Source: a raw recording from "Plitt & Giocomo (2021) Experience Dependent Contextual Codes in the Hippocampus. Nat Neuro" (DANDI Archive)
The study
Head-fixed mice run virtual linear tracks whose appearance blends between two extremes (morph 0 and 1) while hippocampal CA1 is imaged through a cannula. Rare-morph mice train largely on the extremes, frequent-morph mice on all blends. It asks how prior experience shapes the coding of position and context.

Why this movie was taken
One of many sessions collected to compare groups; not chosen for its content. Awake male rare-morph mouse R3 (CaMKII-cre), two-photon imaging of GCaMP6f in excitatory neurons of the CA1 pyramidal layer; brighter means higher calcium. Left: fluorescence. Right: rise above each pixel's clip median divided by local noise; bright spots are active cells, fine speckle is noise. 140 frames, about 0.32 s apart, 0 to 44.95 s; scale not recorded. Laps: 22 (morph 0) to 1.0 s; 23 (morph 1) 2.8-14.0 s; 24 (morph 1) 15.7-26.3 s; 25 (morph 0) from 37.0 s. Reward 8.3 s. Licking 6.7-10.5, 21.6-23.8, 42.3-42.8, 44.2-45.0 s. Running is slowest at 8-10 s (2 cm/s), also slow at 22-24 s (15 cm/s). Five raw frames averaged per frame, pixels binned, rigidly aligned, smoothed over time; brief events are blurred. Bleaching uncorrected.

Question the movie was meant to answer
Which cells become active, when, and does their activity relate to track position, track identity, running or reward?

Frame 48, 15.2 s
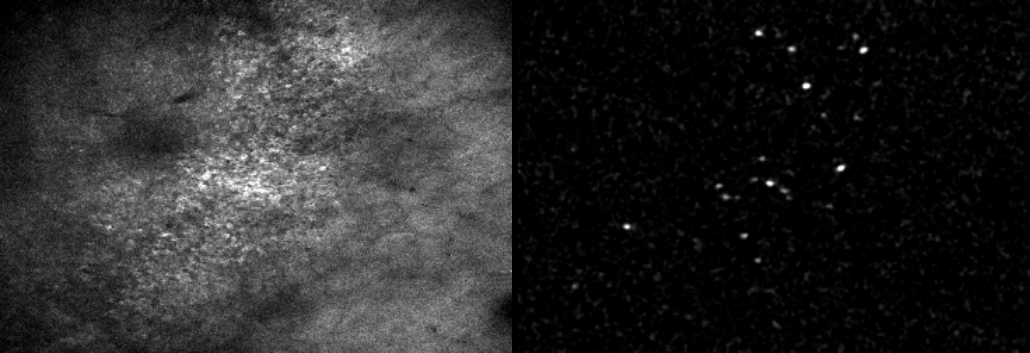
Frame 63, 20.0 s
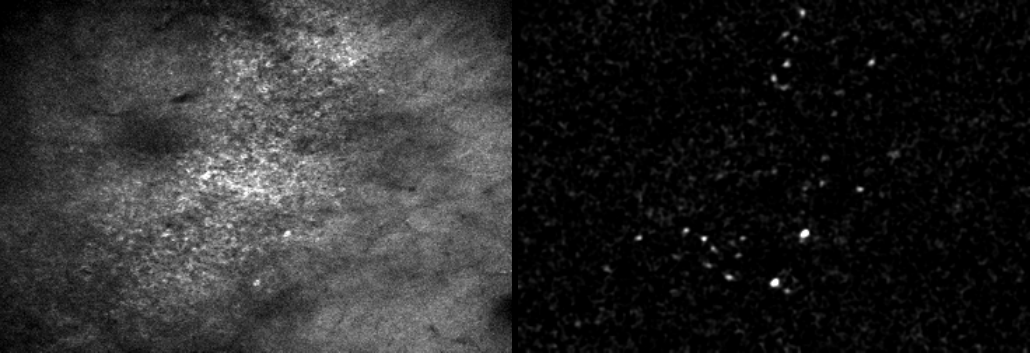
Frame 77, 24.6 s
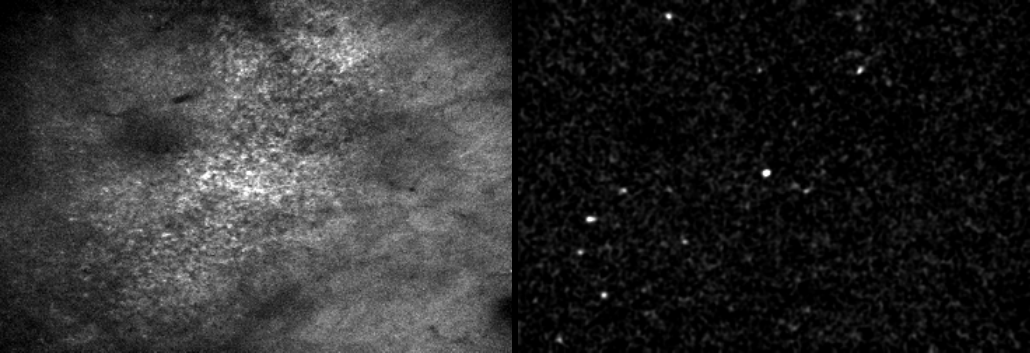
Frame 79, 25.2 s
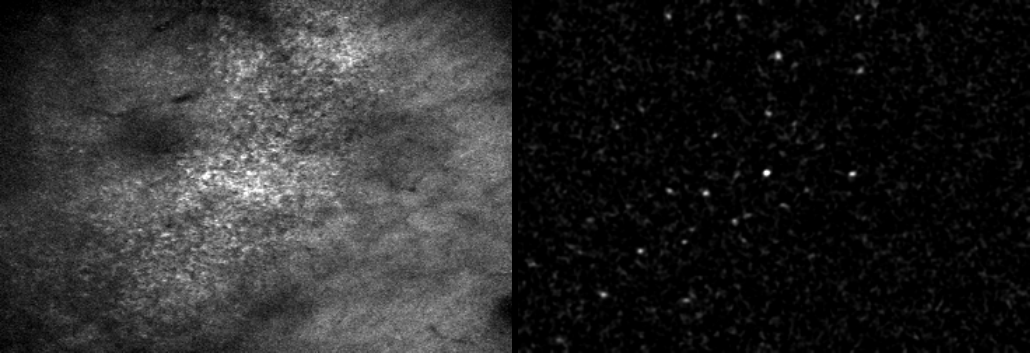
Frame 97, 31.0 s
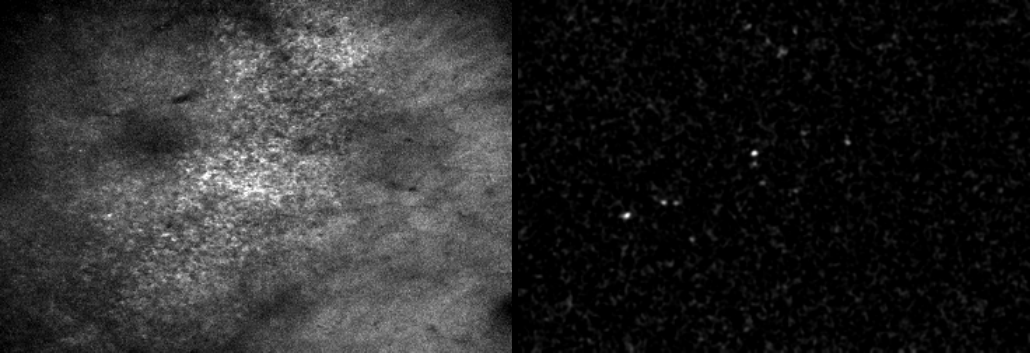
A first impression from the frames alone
Several cells active after the rewarded stop on morph 1 reappear in the morph 0 lap, not in the next morph 1 lap. Seen: at 12.6-13.9 s, late in lap 23 (morph 1), at least four spots (one weak at 12.6 s, one weak at 13.9 s) coincide with spots in lap 25 (morph 0): two lower cells bright together at 41.1-41.4 s, a mid-band cell at 43.3-43.7 s, and one member of the mid-band pair at 42.4-43.3 s. I do not find these four in the lap 24 sheets. This stretch is where laps 23 and 24 failed to match. Inference: after the stop, CA1 may have briefly expressed part of the other track's ensemble, a flicker between maps, instead of simply losing the morph 1 sequence. Ordinary cells with fields on both tracks and unreliable firing on lap 24 are the simpler alternative.

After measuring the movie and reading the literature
Shared cells after a stop, not map-switching
After one rewarded stop on a virtual track, a few of the mouse hippocampal cells then active (6 of 37) fired again on a second track, mostly at other positions, but the population did not take on the second track's pattern, so ordinary cells active on both tracks are the likelier explanation.

First, what is missing. The decisive test, a track decoder trained on other laps and applied after many rewarded stops, cannot be run: this clip has one such stop and a partial morph 0 lap. Two checks came out partly against my reading and are given below.

The cells. A, B and C fire at the same pixels late in lap 23 and in lap 25 and are silent in lap 24; B is weak the first time. D is marginal and peaks just after lap 23 ends. A fifth apparent match was two neighbouring cells. The list is selective: of 37 active regions at 10.7-14.3 s, 4 recur only in lap 25, 6 only in lap 24, 2 in both and 25 in neither. Nor is the morph 1 sequence lost to the end: laps 23 and 24 agree up to 200 cm (r 0.62-0.81), not at 250-400 cm, and again at 400-450 cm (0.47).

Against a map switch: the lap 23 by lap 25 matrix never exceeds 0.09. The 12-13 s vector reaches 0.145, within a cell-shuffle null (p 0.27), and 0.09 without A, B and C. Most true pre-stop matches give 0.67-0.84. A, B and C fire 77-126 cm apart on the two tracks. Sharing of 6 in 37 is ordinary beside 10/53, 5/23, 9/59 and 6/57 across tracks in the same mouse's other session.

For it: within this clip sharing is enriched after the stop (6/37 against 8/164, p 0.025; p 0.063 after scanning all windows), and at 12.0-12.6 s lap 25 matches slightly better than lap 24 (0.15 against 0.07 at best). The excess fades at the strictest threshold. In the other session post-reward cells also matched the morph 0 lap better, but its morph 1 lap is not position-matched. I therefore call the switch unsupported, not disproved.

Seen: a few cells active on both tracks. Inferred: that this is ordinary partial remapping (nearest opened paper PMC7282808), and that reward or stop position split laps 23 and 24 (goal-referenced cells). Stop-aligned correlations are weak. The claim covers one stop in one mouse.

Could processing make it? Averaging, 2x2 binning and smoothing can merge neighbours and blur timing, which weakens D and one of the six, but cannot make A-C: they appear in the left panel (A and B unsaturated, C with 9 saturated pixel-frames). Excerpting matters more: one stop was cut from a long session, and morph 0 at 330-413 cm is missing. Theta-scale flicker is unresolvable at 0.32 s. The source paper could not be opened.

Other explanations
1) Flicker to the morph 0 map, about 6%. For: the enrichment and the 12.3-12.6 s preference above; A and B co-active in both laps. Against: no population-level match, different positions, morph 1 resumes by 13.3 s. Limits: morph 0 at 330-413 cm is unseen; 0.32 s frames cannot show theta-scale flicker. 
2) Post-stop, goal- or run-onset cells common to both tracks, about 12%. For: known cell class; sharing concentrated around the stop. Against: A and B fire in lap 25 before licking at 42.3 s and before any marked stop; stop-aligned match is weak. 
3) Neighbouring cells merged by binning, about 5% for A-C, higher for D and ROI (213,234). For: about 2.7 coincidences expected by shift. Against: A-C are centred at the same pixel. 
4) Motion, focus or display artefact, about 2%: shifts up to 1 px (record), isolated spots, no inverted events.

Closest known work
Nearest: PMC7282808 (opened by passage), a modelling paper whose introduction reviews remapping as virtually always partial, some fields shared between contexts. Same: a minority of cells active on both tracks. Differs: no comparable recording. Nothing beyond this is left as new, except an unproven enrichment after one stop. 
PMC12229899 (opened by passage): reward-relative CA1 cells in virtual tracks. Differs: many trials, identified cells. 
PMC12229891 (opened by passage): goal-referenced CA1 cells cluster at run onset after reward, similar sequences after unrewarded run starts. Differs: treadmill. 
PMC9636178 (opened by passage): lower reward expectation reduces field reliability. Differs: sustained extinction. 
PMC5575492 and PMC6117099, opened by passage: flicker between maps after cue switches in CA3. Differs: theta-scale, decoded population shows the other map. 
PMC9065029 (opened by passage): context morphs in CA1 over days; no within-lap switching in the passages read.

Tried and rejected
Could not be run: a track decoder trained on other laps (clip holds one partial morph 0 lap) and repeats over other rewarded stops. Fifth match at (293,181)/(295,177): different spots. Stop-aligned laps 23/24: weak, not claimed. Registering the other R3 session: same field (161 patches, shift 41, 42 px), but morph 1 control cells do not keep their tuning (22 located, 1 and 0 active in its two morph 1 laps), so it cannot label A-D. There A fired on morph 0 (41 cm); C fired on morph 0 weakly (z 4.0) and morph 1 (5.5); B and D were silent. 'More cells recur in lap 24 than in lap 25' holds for 10.7-14.3 s (8 vs 6) but not for 10.7-13.2 s (4 vs 5), so it is not used against flicker in the early part.

